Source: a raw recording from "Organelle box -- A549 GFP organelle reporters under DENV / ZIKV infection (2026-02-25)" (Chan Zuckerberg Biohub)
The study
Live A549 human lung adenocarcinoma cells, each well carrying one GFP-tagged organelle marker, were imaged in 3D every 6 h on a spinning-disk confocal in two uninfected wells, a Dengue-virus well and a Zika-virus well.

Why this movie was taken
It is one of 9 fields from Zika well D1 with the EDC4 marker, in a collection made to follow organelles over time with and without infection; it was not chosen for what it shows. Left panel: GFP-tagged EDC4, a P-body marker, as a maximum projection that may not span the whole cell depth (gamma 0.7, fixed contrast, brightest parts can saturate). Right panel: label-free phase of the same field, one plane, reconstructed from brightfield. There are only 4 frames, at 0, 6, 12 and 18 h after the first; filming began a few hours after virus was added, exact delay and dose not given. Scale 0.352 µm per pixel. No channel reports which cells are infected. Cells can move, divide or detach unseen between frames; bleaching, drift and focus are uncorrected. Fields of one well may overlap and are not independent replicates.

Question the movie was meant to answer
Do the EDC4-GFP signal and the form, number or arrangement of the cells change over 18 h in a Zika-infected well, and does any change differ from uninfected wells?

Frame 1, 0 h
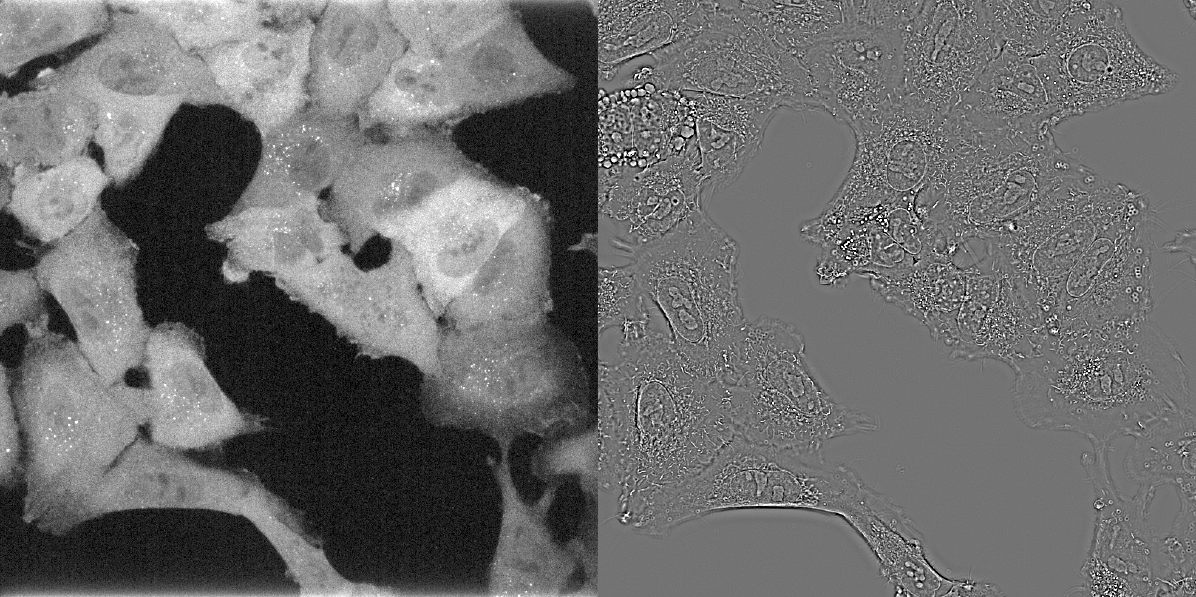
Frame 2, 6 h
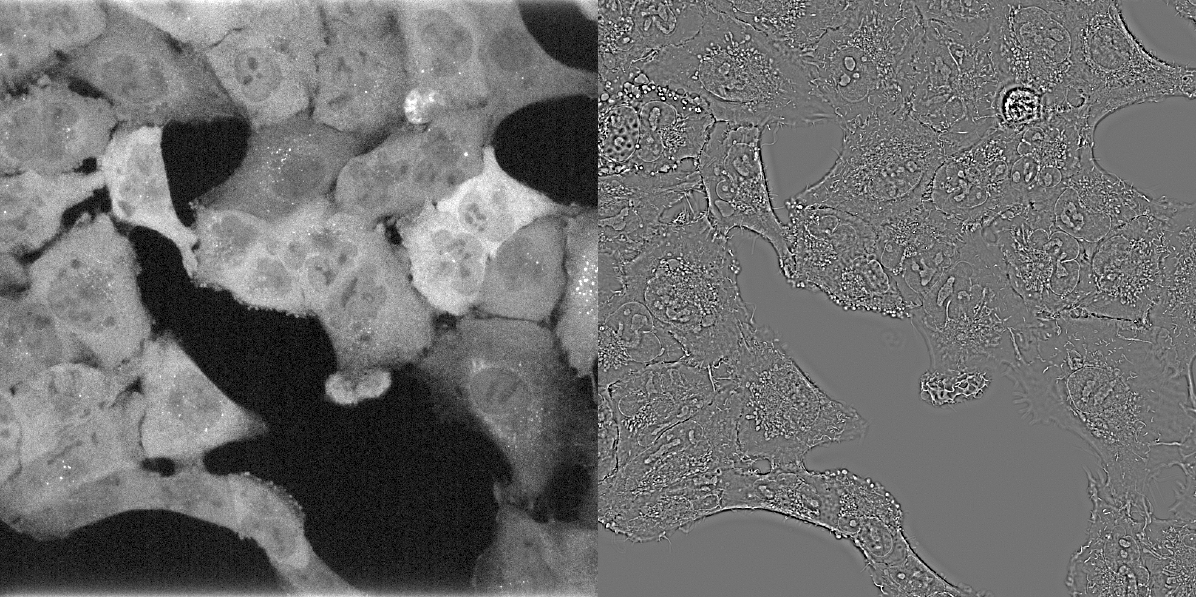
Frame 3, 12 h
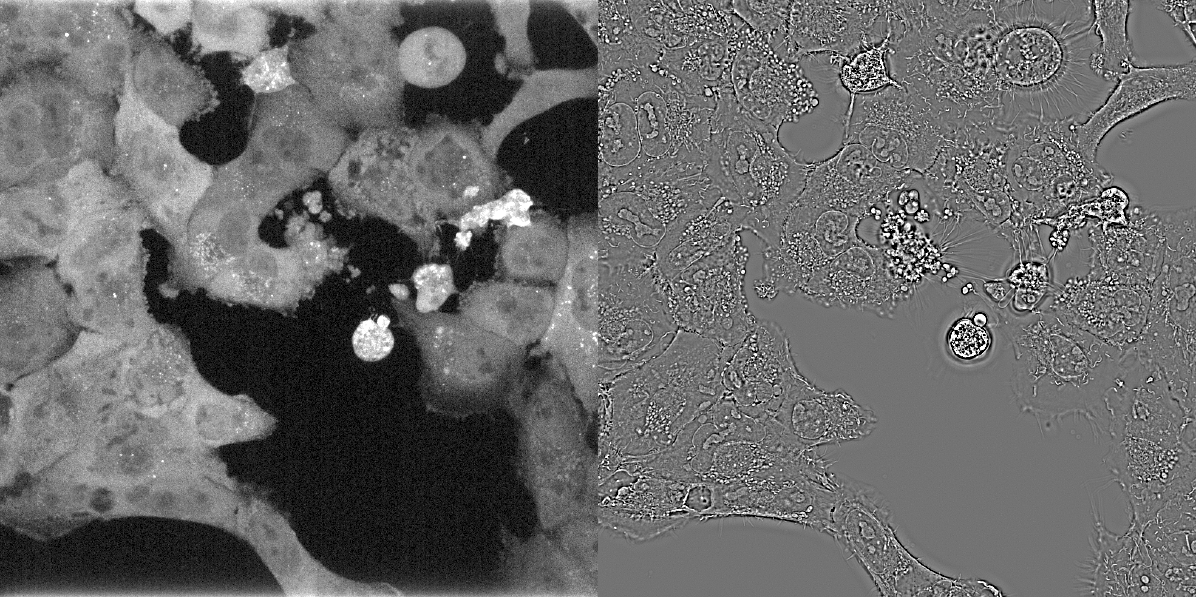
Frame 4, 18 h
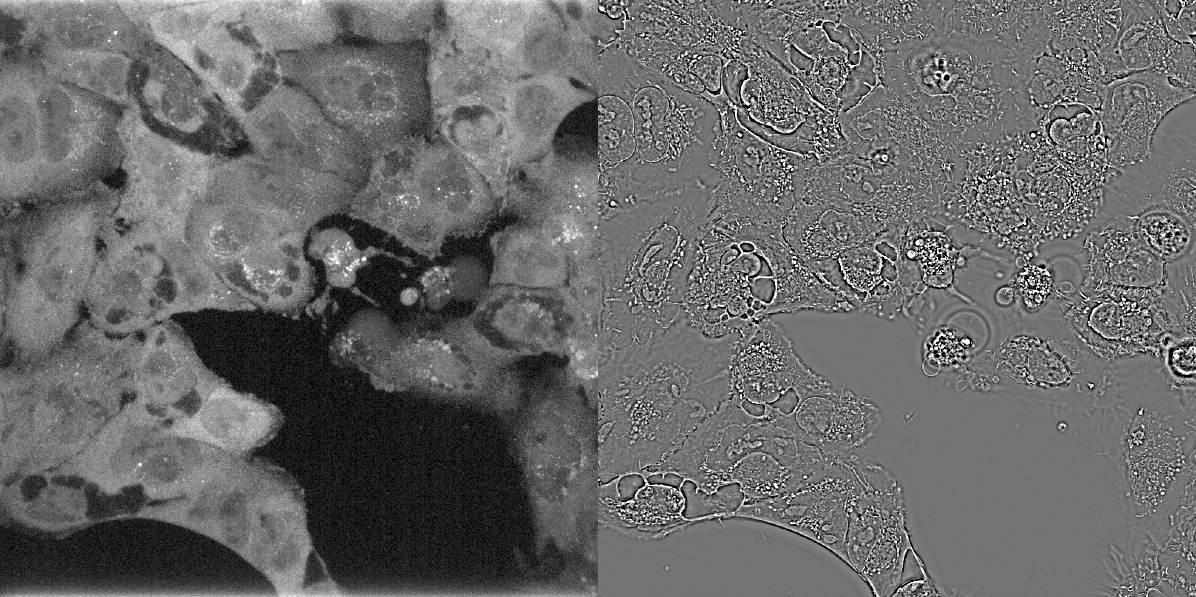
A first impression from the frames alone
Near-synchronous onset of large EDC4-excluding compartments curving around nuclei. Only isolated small vacuoles or patches are seen at 12 h, but by 18 h at least seven separated cells have large, sharply bounded compartments with strong phase outlines. The onset within about one interval, in cells both far from and near the corpses, suggests a threshold response of individual cells rather than a local effect of cell death. Reported Zika-induced ER vacuolation makes infection a plausible cause. Three uninfected fields lack such cells, but only one Zika well exists and infection is unmarked.

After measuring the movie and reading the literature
Large clear vacuoles fill Zika-well cells late
By the last frame (18 hours), about eight lung cells in this field of a Zika-treated well had large clear vacuoles beside or around their centres; none were seen in the two uninfected fields or the one sparser Dengue field opened, which fits, but does not prove, the vacuole formation already reported for Zika virus.

What would settle the cause is missing: no infection marker, no ER or endosome marker, one Zika well. My scoring was by eye and not blind, and my detectors do not separate Zika from control fields reliably.

What is seen: at 18 h eight cells in the main field (total not counted) hold large compartments that exclude EDC4-GFP and have phase outlines. In four of four cells sampled, the lumen carries about 17-50% of the cytoplasmic signal and exceeds open background. At 0 and 6 h none is evident; at 12 h one lower-left cell has a precursor.

By eye, such cells occur in three of three Zika fields and none of three controls (two uninfected, one Dengue). Two Zika fields overlap, leaving two regions of one well, and the Dengue field is sparse. The numbers are weaker. A phase-plus-GFP detector found 1, 0, 2 and 9 objects over time in the main movie, and 3 and 5 at 18 h in ZIKV_5 and ZIKV_4, but also 3 at 18 h in uninfected2_4, with more area than ZIKV_5. Two of those three were cropped and show no outlined vacuole; the third was seen only in the whole frame. The detector misses the upper-left ring and the 12 h precursor. A GFP-only detector rose in uninfected fields too, mainly on gaps.

Could the images mislead? In a maximum projection, cytoplasm above or below hides a vacuole rather than creating one, but a shallow stack could make a lumen look emptier or deeper than it is, and narrow gaps can read above background. The phase panel is one plane and not a projection, and it shows closed outlines. The selection of fields could mislead: I opened three of nine Zika and two of eighteen uninfected fields.

The compartments often border a granular perinuclear island, some with a smooth GFP-bright body that I cannot identify. Synchrony and a per-cell threshold are not shown: frames are 6 h apart, and earlier vacuoles appear in ZIKV_5 at 12 h and ZIKV_4 at 6 h.

Zika-associated vacuolation is the best explanation, at about 65%. The nearest paper opened is a review describing ER-derived vacuoles and paraptosis-like death; its primary source was unavailable. Against it, wild-type A549 kept confluency in one low-dose study. Endosomal swelling, well stress and cell-in-cell structures remain open. What may be new is only a live A549 example. The archive's NCLN (ER) marker could help test the origin.

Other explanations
1. Macropinocytic or endolysosomal swelling, about 13%. For: clear separate lumens; a drug gives methuosis-like vacuoles in A549 (abstract). Against: no such trigger is known here. Needed and not available: fluid-phase tracer or endosome marker. 
2. Well-specific stress unrelated to infection (medium, inoculum, light), about 13%. For: one Zika well. Against: the two uninfected wells, filmed on the same schedule, lack it by eye, one field each. Needed: more Zika wells. 
3. Cell-in-cell structures or engulfed corpses as the main cause, about 7%. For: granular islands partly ringed by a lumen; corpses nearby at 12 h; one round cell in ZIKV_5 (220-340,430-530) looks like this. Against: islands are not as bright as the corpses, and several cells have small lumens beside the island. Needed: z-stacks, membrane label. 
4. Gaps between cells or projection and focus effects, about 2%. For: the GFP-only detector mostly found gaps in controls, and narrow gaps may read above background. Against: closed phase outlines inside cells.

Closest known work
Nearest paper opened: PMC6971992 (review), which describes extensive ER-derived vacuoles in Zika-infected cells by time-lapse and electron microscopy, ending in paraptosis-like death. Same: large vacuoles late in Zika-exposed cells. Differs: infection known and ER origin shown there; not A549 in the passages read. 
Its source, Monel et al. 2017 (PMC5470047), could not be opened; known only through citing papers, which name HeLa, fibroblasts and astrocytes. 
PMC7508361 (opened): vacuoles in infected human myoblasts at 48 h by electron microscopy. Other cell type. 
PMC9555206 (opened): vacuoles increase at 72 h in infected neural progenitors. Other cell type. 
PMC7349056 (opened by passages): Zika in A549; apoptosis when RIG-I is lost; no vacuole passage returned. 
PMC9267113 (abstract only): drug-induced methuosis-like vacuoles in A549, no virus. 
PMC7697661 (abstract only): vacuoles in infected neural progenitors. 
Left as new: at most the live A549 example and its island-like shape; I found no such report in ten searches, which is not proof of absence.

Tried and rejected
GFP-only detector: marked gaps between cells, 12 and 16 objects at 18 h in the uninfected fields against 24 in the main movie. First form of the second detector gave no output; rewritten, it still misses large vacuoles and the 12 h precursor, so it is reported but does not carry the claim. Of its three hits in uninfected2_4 at 18 h, two at the top were cropped and fall in or beside a dim cell with bright puncta, one of them apparently on its nucleus, with no outlined vacuole; the third was not cropped and shows no obvious vacuole in the whole-frame view. My earlier draft wrongly implied that all three were cleared by crops, called the detector counts lower bounds, and said the Dengue field was negative at all times by eye. Not done: blind scoring, total cell counts, tracking. Other folders present in the sandbox were not read, since only five movies may be opened.

